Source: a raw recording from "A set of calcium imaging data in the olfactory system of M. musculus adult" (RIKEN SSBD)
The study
In vivo two-photon GCaMP imaging of the adult mouse olfactory system (sensory neurons, their axon terminals in glomeruli, mitral/tufted cells), comparing activity during nasal airflow (natural breathing, artificial sniffing or continuous flow) and during odors at several dilutions.

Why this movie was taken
It is one of a series with benzaldehyde or valeraldehyde under periodic or continuous airflow. This one is benzaldehyde 1:100 with periodic airflow, one artificial sniff per 0.6 s; odor, dilution and airflow are inferred from file labels (airflow also from the series' signals). Filmed are olfactory bulb mitral/tufted cells, probably dendrites in glomeruli (inferred); the GCaMP variant and mouse line are not given. Both panels show the same 509 x 24 µm strip, 0.66 µm per pixel. Top: fluorescence (gray, lightly smoothed). Bottom: dF/F against the mean of 47-52 s, blurred 4 µm: black no change, red +30%, yellow +80%, white +150% or more, blue -25%, cyan -50%. 207 frames, 0.106 s apart, each the mean of 3 scans, cover 47.0-68.8 s of a 76 s recording. Stimulus times are not recorded; odor onset near 54 s is only inferred from sampled trials. No motion or bleaching correction; detector offset not subtracted.

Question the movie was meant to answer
Does mitral/tufted calcium change during sniff-like airflow and odor, and if so when and where along the strip?

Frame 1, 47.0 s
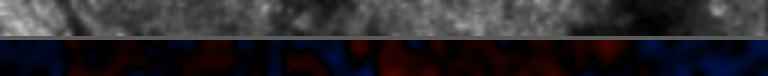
Mitral and tufted cells, the output neurons of the olfactory bulb, are filmed here, probably where their apical dendrites branch into tufts inside glomeruli. From other work, each glomerulus gathers axons of sensory neurons sharing one odorant receptor. Those axons release glutamate onto the tufts, while periglomerular and short-axon cells restrain both partners. Calcium enters the dendrites through voltage-gated channels and NMDA receptors, and GCaMP reports it with a lag. Sensory neurons also respond to airflow itself, probably partly through mechanosensitivity, so sniffing alone can pace the bulb. The experiment drives one artificial sniff every 0.6 s, then adds benzaldehyde, to ask how odor input combines with that rhythm in different glomeruli.

At present the cells are near resting activity, presumably in clean air. GCaMP fills mottled neuropil patches, plausibly parts of several glomeruli, separated by dim gaps that could be vessels or unlabelled cells. Calcium signal sits slightly above the 47–52 s mean in much of the central neuropil and slightly below it toward both ends. Because that mean spans about eight sniffs, these small differences could reflect sniff phase differing between glomeruli, but noise or slight tissue movement would look similar in one frame.

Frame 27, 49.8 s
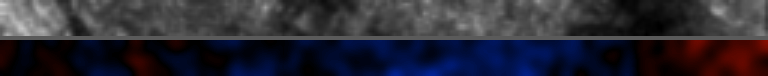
The mitral/tufted dendrites are already following the airflow rhythm, with no sign yet of an odor response. Calcium in the long central neuropil completes one swing per 0.6 s cycle, from about 8% below its mean (near 47.4, 48.1, 48.6, 49.2 and 49.8 s) to about 6% above it between these troughs. So regular a cycle makes pure noise very unlikely. In companion trials with continuous airflow the rhythm is absent, so pulsed airflow is probably its pacemaker.

The bright end swings almost as much, about ±6%, and peaks slightly less than 0.1 s after the centre. The neuropil between these two varies by only about 1%, so airflow coupling probably differs between neighbouring glomeruli.

The neuropil beyond the dim gap does roughly the opposite, peaking near the centre's troughs. Its glomerulus may be driven at another phase, through sensory neurons or periglomerular inhibition; in anesthetized mice, mitral and tufted cells also prefer different sniff phases [PMC7378796]. Sideways movement there is only about 0.1 µm, but movement in depth could contribute. Slow GCaMP decay probably blunts the true oscillation.

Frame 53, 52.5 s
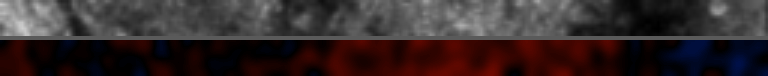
The mitral/tufted cells are still paced by airflow alone. Calcium in the central neuropil is low at 49.8 and 51.6 s, high at 50.2 and 52.5 s, and near its mean at 52.1 s, with full swings in every cycle between. The swings have not grown and the baseline has not risen, so nothing yet suggests odor.

The neuropil beyond the dim gap is not an exact mirror: at 52.1 s it is already bright while the centre is only near its mean, and at 51.1 s it is near its mean while the centre is slightly low. An offset within the cycle fits two glomeruli with different sniff timing, set by their sensory input or local inhibition, although airflow-locked movement remains possible.

The bright end follows the centre closely, peaking at 50.2 s and again at 50.8, 51.3 and 52.0 s, with troughs between. Its swing of about ±5–6% is nearly as large as the centre's, whereas its neighbour's rhythm is barely above noise. Airflow therefore drives the bright end well, and sniff coupling varies between glomeruli.

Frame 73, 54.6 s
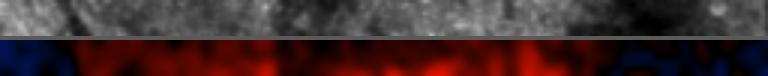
The mitral/tufted dendrites now depart from the airflow rhythm, probably as the odor response begins. Until 54.5 s the central neuropil keeps its full sniff-paced pattern, with peaks of +6 to +9% near 53.1, 53.7 and 54.3 s and troughs of about -7 to -8% near 52.8, 53.4 and 54.0 s. At 54.6 s the cycle predicts another trough, and calcium had already dipped to -3%. Instead it turns upward to about +12% on average, with local hotspots near +30%, the strongest so far.

The neuropil between the centre and the bright end, whose sniff rhythm was barely detectable, rises to about +9%, so its glomerulus is probably newly recruited. Benzaldehyde-driven glutamate release would explain calcium entry at the wrong airflow phase, though a change in airflow timing could contribute.

The bright end dips by about 4%, within its usual sniff trough, so lateral inhibition is not needed. Beyond the gap, the rise expected near 54.5 s is present but small. Later sniffs must show whether these changes persist.

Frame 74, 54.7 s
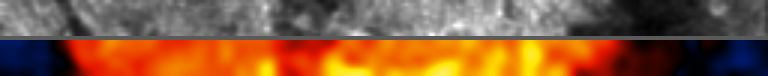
The mitral/tufted dendrites now respond strongly, almost certainly to benzaldehyde. Within about 0.1 s, calcium in the central neuropil and its neighbour toward the bright end jumps from at most about +30% to roughly +40–80%. Sniff-paced swings were far smaller, so altered airflow timing alone is now an unlikely explanation. Movement is too, because the neuropil brightens in place.

So steep a rise suggests synchronous depolarization, probably as sensory glutamate triggers bursts that open dendritic calcium channels. In other work, electrical coupling and glutamate spillover synchronise cells sharing a glomerulus. The two neuropil areas rise together, so they may be separate benzaldehyde-sensitive glomeruli or parts of one.

The response stops abruptly at the bright end, which stays below baseline, as does much of the neuropil beyond the dim gap. Their sensory input may be insensitive to this odor, with sniff phase or lateral inhibition producing the dip. The gap's rising near edge could be scattered light or sparse dendrites.

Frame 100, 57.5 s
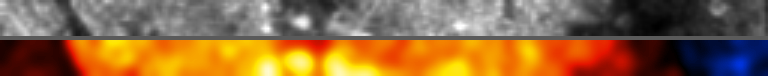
The mitral/tufted cells sustain their odor response while the sniff rhythm rides on top of it. Calcium in the central neuropil is strongest in the first two sniffs, reaching about +95% at 55.0 and 55.4 s. Its sniff peaks then fall to +85% at 56.1 s and +77% at 57.3 s, while troughs settle near +50%. Each sniff probably renews sensory glutamate release before calcium and GCaMP can decay, and swings are about twice as large as before odor.

At matching phases, the centre drops from +89% at 55.1 s to +57% at 57.5 s, whereas its neighbour holds near +62–65%. This favours separate glomeruli, the centre adapting faster. Between them, a rounded structure roughly 10 µm wide, plausibly a tufted or periglomerular soma, rises about 0.1 s later than the neuropil and climbs over several sniffs to about +100%. It also follows each sniff, so it is driven in phase with the neuropil around it.

The bright end peaks at +14% in the first two sniffs, then returns to about its usual swing, so it may receive brief weak odor drive. The neuropil beyond the gap stays below baseline at every phase, by about 3–13%. Reduced sensory input or lateral inhibition could cause this; movement in depth remains possible.

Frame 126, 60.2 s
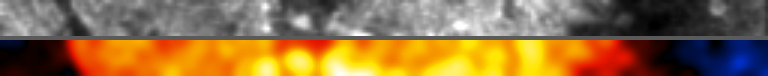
The mitral/tufted cells hold their odor response and keep renewing it in step with airflow. Each 0.6 s cycle takes calcium in the central neuropil from about +42–51% (near 57.6, 58.2, 58.9, 59.4 and 60.0 s) to about +73–78% (near 57.9, 58.5, 59.1, 59.7 and 60.2 s). Rise and fall take similar times, and the peak comes at roughly the pre-odor phase. Benzaldehyde thus probably strengthens each sniff's glutamate input without greatly shifting its timing.

The bright end lags by about 0.1 s: at 58.4 and 60.2 s it is near baseline while the centre is high, and it is slightly raised at 57.5 and 59.3 s as the centre declines. The neighbour's sniff peaks slip from about +69% to +62%, hinting that slow adaptation now reaches it, while the centre's have nearly levelled off.

The neuropil beyond the gap remains 7–14% below baseline but dips deepest at the centre's trough, so its earlier opposite rhythm is gone. A similar dip recurs in companion benzaldehyde trials, including continuous airflow. Sideways displacement of about 0.3 µm explains little of it, which favours reduced activity, although movement in depth remains possible. Suppressed mitral/tufted calcium in other work usually accompanies reduced glutamate input [PMC8059884], so lateral inhibition need not be the cause.

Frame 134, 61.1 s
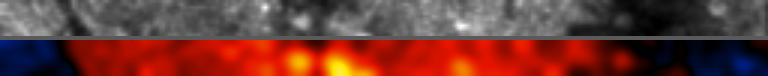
The mitral/tufted cells are losing their odor drive, probably because benzaldehyde delivery has just ended. Calcium in the central neuropil holds near +60–80% until 60.3 s, then falls to about +30% by 60.7 s. A trough was due then, but the rebound expected at 60.8–61.0 s is only a faint rise, suggesting that clean-air sniffs now deliver much less glutamate. The neighbour declines more steadily, without a clear rebound, which fits its weak pre-odor airflow coupling.

The rounded structure and the bright process beside it stay well above the surrounding neuropil. They may clear calcium more slowly or keep firing.

At 61.1 s the bright end is below baseline, whereas at the matching phases of 57.5 and 59.3 s it was slightly raised; it may have lost weak odor excitation or be inhibited. Beyond the gap, the neuropil is deepest at 60.5–60.7 s, then recovers toward baseline. Recovery as the odor response fades favours odor-linked inhibition, although displacement could also reverse.

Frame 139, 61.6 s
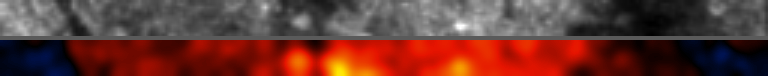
The mitral/tufted dendrites still follow the sniffs as their odor response fades. Calcium in the central neuropil falls to roughly +20% at 61.2–61.3 s, where the 0.6 s cycle predicts a trough, then climbs within about 0.3 s to around +36%, easing slightly by 61.6 s. This rebound is clearer than the one before it, though it reaches only about half the level of 60.2 s. Its size, about 15 points, matches the swings seen before odor. Airflow alone could therefore supply it, riding on calcium that has not returned to baseline; extra glutamate from lingering benzaldehyde is not required for the swing itself.

The neighbour keeps declining without rebounding, which strengthens the case for separate glomeruli. The rounded structure slowly dims, while the process beside it stays near +60% overall, its brightest part near +80%.

Both ends dip most around the centre's trough and approach baseline by 61.6 s. Beyond the gap, the renewed dip means the earlier recovery was partly sniff phase, making it weaker evidence for odor-linked inhibition; displacement remains possible.

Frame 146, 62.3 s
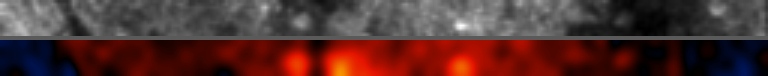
The mitral/tufted dendrites in the centre have stopped losing drive, settling into swings of the pre-odor size on a raised floor. Calcium in the central neuropil bottoms near +20% at 61.7–61.8 s, climbs over about 0.3 s to around +35% at 62.0–62.2 s, then falls to about +20% by 62.3 s. This roughly 15-point swing is no larger than those before odor, so each airflow pulse probably gives its ordinary sensory drive. What has changed is the floor beneath it. Companion trials with continuous airflow also keep a raised floor after benzaldehyde, but without the rhythm, so the floor does not depend on sniff pulses. Residual odor or lasting bulb excitability could hold it up.

The neighbour sinks toward +10% with no clear rebound, as expected if its odor input has gone. The rounded structure fades gradually too. The process beside it follows the centre's sniffs, so it is probably still driven there rather than simply clearing calcium slowly.

Beyond the gap, calcium dips deepest near the centre's trough but nears baseline at 62.3 s, after the centre has peaked. This lag hints that its pre-odor timing offset is returning, though displacement remains possible.

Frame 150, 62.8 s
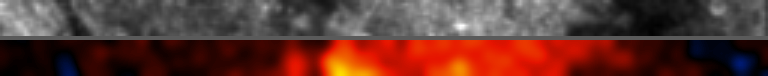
The mitral/tufted dendrites in the centre respond to another sniff, while their neighbour has almost fallen silent. Calcium in the central neuropil bottoms near +17% at 62.5 s, climbs over about 0.2 s and holds near +32% at 62.7–62.8 s, as the 0.6 s cycle predicts. The peak is only slightly lower than the last, although the odor has probably ended. The process beside the rounded structure rises with it, its brightest part reaching about +80%.

The neighbour drifts to within about 5–7% of baseline without a sniff peak. The centre's floor stays up while the neighbour's falls, so general slow GCaMP decay is an unlikely explanation. In other work, glutamate onto mitral/tufted dendrites returns slowly after odor offset in some glomerulus–odor pairs [PMC8059884]. Here that could reflect a receptor still detecting residual benzaldehyde, and persistent activity within the bulb is an alternative. The rounded structure fades with little sniff modulation, which fits slow calcium clearance.

The bright end stays slightly below baseline until 62.7 s and rises just above it at 62.8 s, so its small lag behind the centre persists. Beyond the gap, calcium also recovers late, though movement could contribute there.

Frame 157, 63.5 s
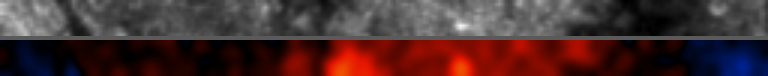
The mitral/tufted dendrites in the centre complete another sniff cycle. Calcium decays from about +32% at 62.8 s to roughly +19% at 63.0–63.1 s, climbs over about 0.2 s to +30% at 63.3 s, then is near +18% again by 63.5 s. Rise and fall are about equally quick, so no slow recovery phase is evident at this sampling. Each sniff probably triggers a brief synchronous burst, followed by calcium clearance and local inhibition. The process beside the rounded structure peaks lower than in the last sniff, its mean near +47% instead of +58%, so its drive varies from sniff to sniff or may be waning.

A bright spot in the central neuropil stays higher than its surroundings but follows the same cycle, from about +35% in the troughs to +44% at the peak. It may be a soma or thick dendrite that is itself sniff-driven. The neighbour stays within a few percent of baseline, its odor response essentially over.

Both ends dip near the centre's trough and recover partly at 63.3 s, near its rise, the far neuropil staying slightly below baseline. Shared airflow input would explain this, but sniff-locked displacement could contribute.

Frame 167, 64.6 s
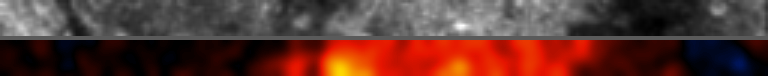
The central mitral/tufted dendrites keep responding to each sniff, with no further loss of drive. Calcium there bottoms near +16–18% at 63.6 s and at 64.2–64.3 s, peaks around +32% at 64.0 s, and reaches +32% again by 64.6 s. The process beside the rounded structure climbs back to its earlier peak, so its weaker previous peak was not a steady waning. A floor that no longer falls, about 3 s after the odor response collapsed, favours residual benzaldehyde or persistent excitability over simple calcium clearance.

The bright spot in the central neuropil again dips at 64.2–64.3 s and recovers with the sniffs. The neighbour stays within about 3% of baseline.

The bright end dips at both troughs and has recovered by 63.9 s with the centre. Neuropil beyond the gap is still low then and reaches baseline only at 64.1–64.2 s, as the centre falls, so its lag returns. Its next dip, at about 64.3–64.5 s, is shallower than that at 63.6–63.8 s, perhaps as suppression relaxes, though sniff-locked displacement could contribute.

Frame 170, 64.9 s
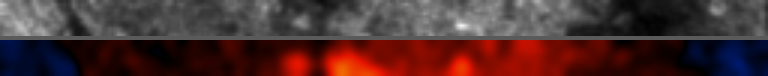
The central mitral/tufted dendrites now pass through the falling half of another sniff cycle. Calcium in the central neuropil drops from about +35–40% at 64.6 s to roughly +20% by 64.8 s, then nearly levels off at 64.9 s, when the 0.6 s cycle predicts a trough. The burst probably ends quickly, after which pumps and exchangers clear calcium, with GCaMP unbinding blunting the fall. The floor still sits above the pre-odor mean, so some drive or uncleared calcium remains.

The process beside the rounded structure falls from about +80% to +60%, following the centre. The rounded structure holds near +30–35% throughout, supporting slow clearance there, and the neighbour stays near baseline.

Neuropil beyond the gap comes closest to baseline at 64.7 s, when the centre is already falling, so its lag repeats. Both ends then dip together by 64.8–64.9 s, consistent with shared airflow input or post-burst inhibition, though sniff-locked displacement remains possible.

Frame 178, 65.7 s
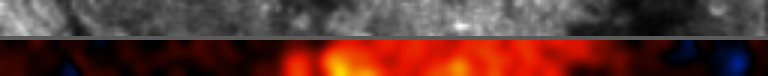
The central mitral/tufted dendrites run through one complete sniff response and begin the next, with no further loss of drive. From a trough near +18%, calcium in the central neuropil climbs by 65.1 s to about +30%, falls sharply to +17–18% at 65.3–65.4 s, then rebounds to about +30% at 65.7 s. The process beside the rounded structure follows, its brightest part approaching +80% on the second sniff. Swing size still equals that before odor, so each airflow pulse probably adds its ordinary drive to a floor that has stayed near +17–20% for several seconds.

The rounded structure dims slightly by 65.4 s, then rises to nearly +30% by 65.7 s. It may therefore also receive weak sniff input, so slow clearance alone looks less likely. The neighbour stays near baseline.

The bright end recovers with the centre by 65.6–65.7 s, whereas neuropil beyond the gap remains low then, having been highest, at about baseline, at 65.2–65.3 s as the centre fell. Its delayed timing persists, although sniff-locked displacement could contribute.

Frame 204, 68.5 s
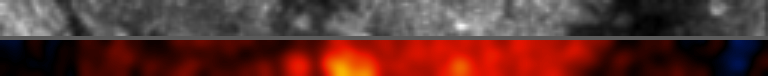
The central mitral/tufted dendrites remain in a raised, sniff-paced state about 8 s after the presumed odor end. Calcium in the central neuropil peaks each cycle at about +31–35%, at 65.8, 66.4, 66.9, 67.6 and 68.1 s. No sniff is missed or clearly weak; at 66.2 s it is simply on its rising phase. The floor between peaks creeps up from about +18% to +24%, so drive is not waning. Residual benzaldehyde alone would be expected to wash out, which makes persistent activity or altered excitability more attractive, but slow baseline drift could also contribute because the neighbour rises from about +3% to +8% meanwhile.

The process beside the rounded structure follows the sniffs strongly. The rounded structure varies only by about 2%, roughly in step, so its sniff input is weak at most. The neighbour shows no clear sniff rhythm.

The bright end is raised at the centre's peaks and near baseline between them. Neuropil beyond the gap comes closest to or just above baseline as the centre falls, keeping its delayed timing. Its dark spot is now much fainter, about -5% compared with -16% during odor. That recovery fits odor-linked suppression, with a small displacement or bleaching remainder.

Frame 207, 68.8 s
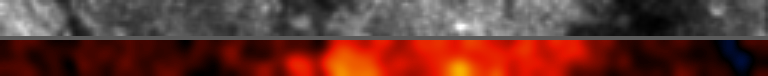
The central mitral/tufted dendrites end the movie still answering a sniff, about 8 s after the presumed odor end. Calcium in the central neuropil climbs from about +27% at 68.5 s to +33% at 68.7 s, on the predicted phase, and is still near +32% at 68.8 s. The process beside the rounded structure peaks at 68.6–68.7 s, then falls, while the bright spot in the centre keeps rising. Dendrites of different cells may follow the same breath with different timing, but one sniff cannot establish that.

The neighbour is only about 8% above baseline and shows no clear sniff peak, so the large after-response remains confined to part of the strip. Whether residual benzaldehyde or persistent activity sustains it is unresolved.

The bright end rises to about +7% by 68.7 s with the centre. Beyond the gap, the local dip is largest at 68.6 s and shrinks at 68.7 and 68.8 s, when the neuropil reaches slightly above baseline. The recovery again comes after the centre's rise; displacement around the faint dark spot could contribute.

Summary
Mitral and tufted cells receive glutamate from olfactory sensory axons in glomeruli, and GCaMP reports the calcium that enters as they depolarize. From 47 to about 54.5 s, presumably in clean air, the central neuropil swings by about ±8% with the 0.6 s sniff cycle. The bright end follows with ±6%, the neuropil beyond the dim gap peaks near the centre's troughs, and the neighbour toward the bright end barely swings. Calcium departs from this pattern at 54.6 s. Centre and neighbour rise together, reaching half their peak at 54.7 s, and the centre peaks near +95% in the first two sniffs, probably because benzaldehyde drives synchronous sensory input. The centre's peaks then adapt to about +75%, while the neighbour's slip only from +74% to +62%; both swing with each sniff until about 60.4 s. The bright end rises only briefly, to +14%, and the far neuropil stays below baseline. Calcium then falls, probably as odor delivery stops. The neighbour returns almost to baseline by about 63 s, but the centre keeps a floor near +17–20% that creeps to +24%, with sniff swings of the pre-odor size on top.

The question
The movie answers largely yes. Calcium in the centre completes a swing in each airflow cycle before, during and after the presumed odor (amplitude about ±8%, ±17% and ±7%). In companion trials with continuous airflow the rhythm is absent before and after odor, so pulsed airflow probably causes it here. At 54.6–54.7 s the centre and neighbour rise steeply, while the bright end and far neuropil do not. Only the centre and adjoining structures remain clearly raised from about 63 to 68.8 s. A second benzaldehyde trial with periodic airflow shows the same overall pattern, weaker in the centre. Without stimulus times, odor onset and end remain inferred, and without an odor-free trial or depth correction, negative responses are less secure.

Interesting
1. The centre's raised floor lasts about 8 s after the presumed odor end, while its neighbour recovers. The sniff swings themselves are no larger than before odor, and continuous-airflow trials keep a raised floor without them, so the floor and the rhythm are separable. Residual benzaldehyde, prolonged glutamate release, seen in other glomeruli after odor offset [PMC8059884], or persistent bulb activity could sustain the floor. The difference is secure; the cause is not. Measure odor at the nostril and image sensory terminals simultaneously.

2. Neuropil beyond the gap dips by about 9% during benzaldehyde. The dip recurs in companion benzaldehyde trials and is hardly changed by allowing for sideways shift, whereas valeraldehyde strongly excites the same neuropil. Reduced sensory drive is one candidate, since other work finds mitral/tufted suppression nearly always accompanied by reduced glutamate [PMC8059884]; lateral inhibition is another. Confidence is moderate because movement in depth is untested. Use a calcium-insensitive reference fluorophore and glutamate imaging, then block GABA receptors locally.

3. The rounded structure, plausibly a tufted or periglomerular soma, rises about 0.1 s later than the neuropil, climbs over several sniffs to about +100%, and follows each sniff by about ±10% during odor. Afterwards it fades to about +20–25% with little modulation, while the adjacent process follows sniffs to the end. Somatic calcium may integrate input that dendrites track breath by breath. Confidence is moderate for the kinetics, low for identity. Label single cells sparsely and image soma and tuft faster.

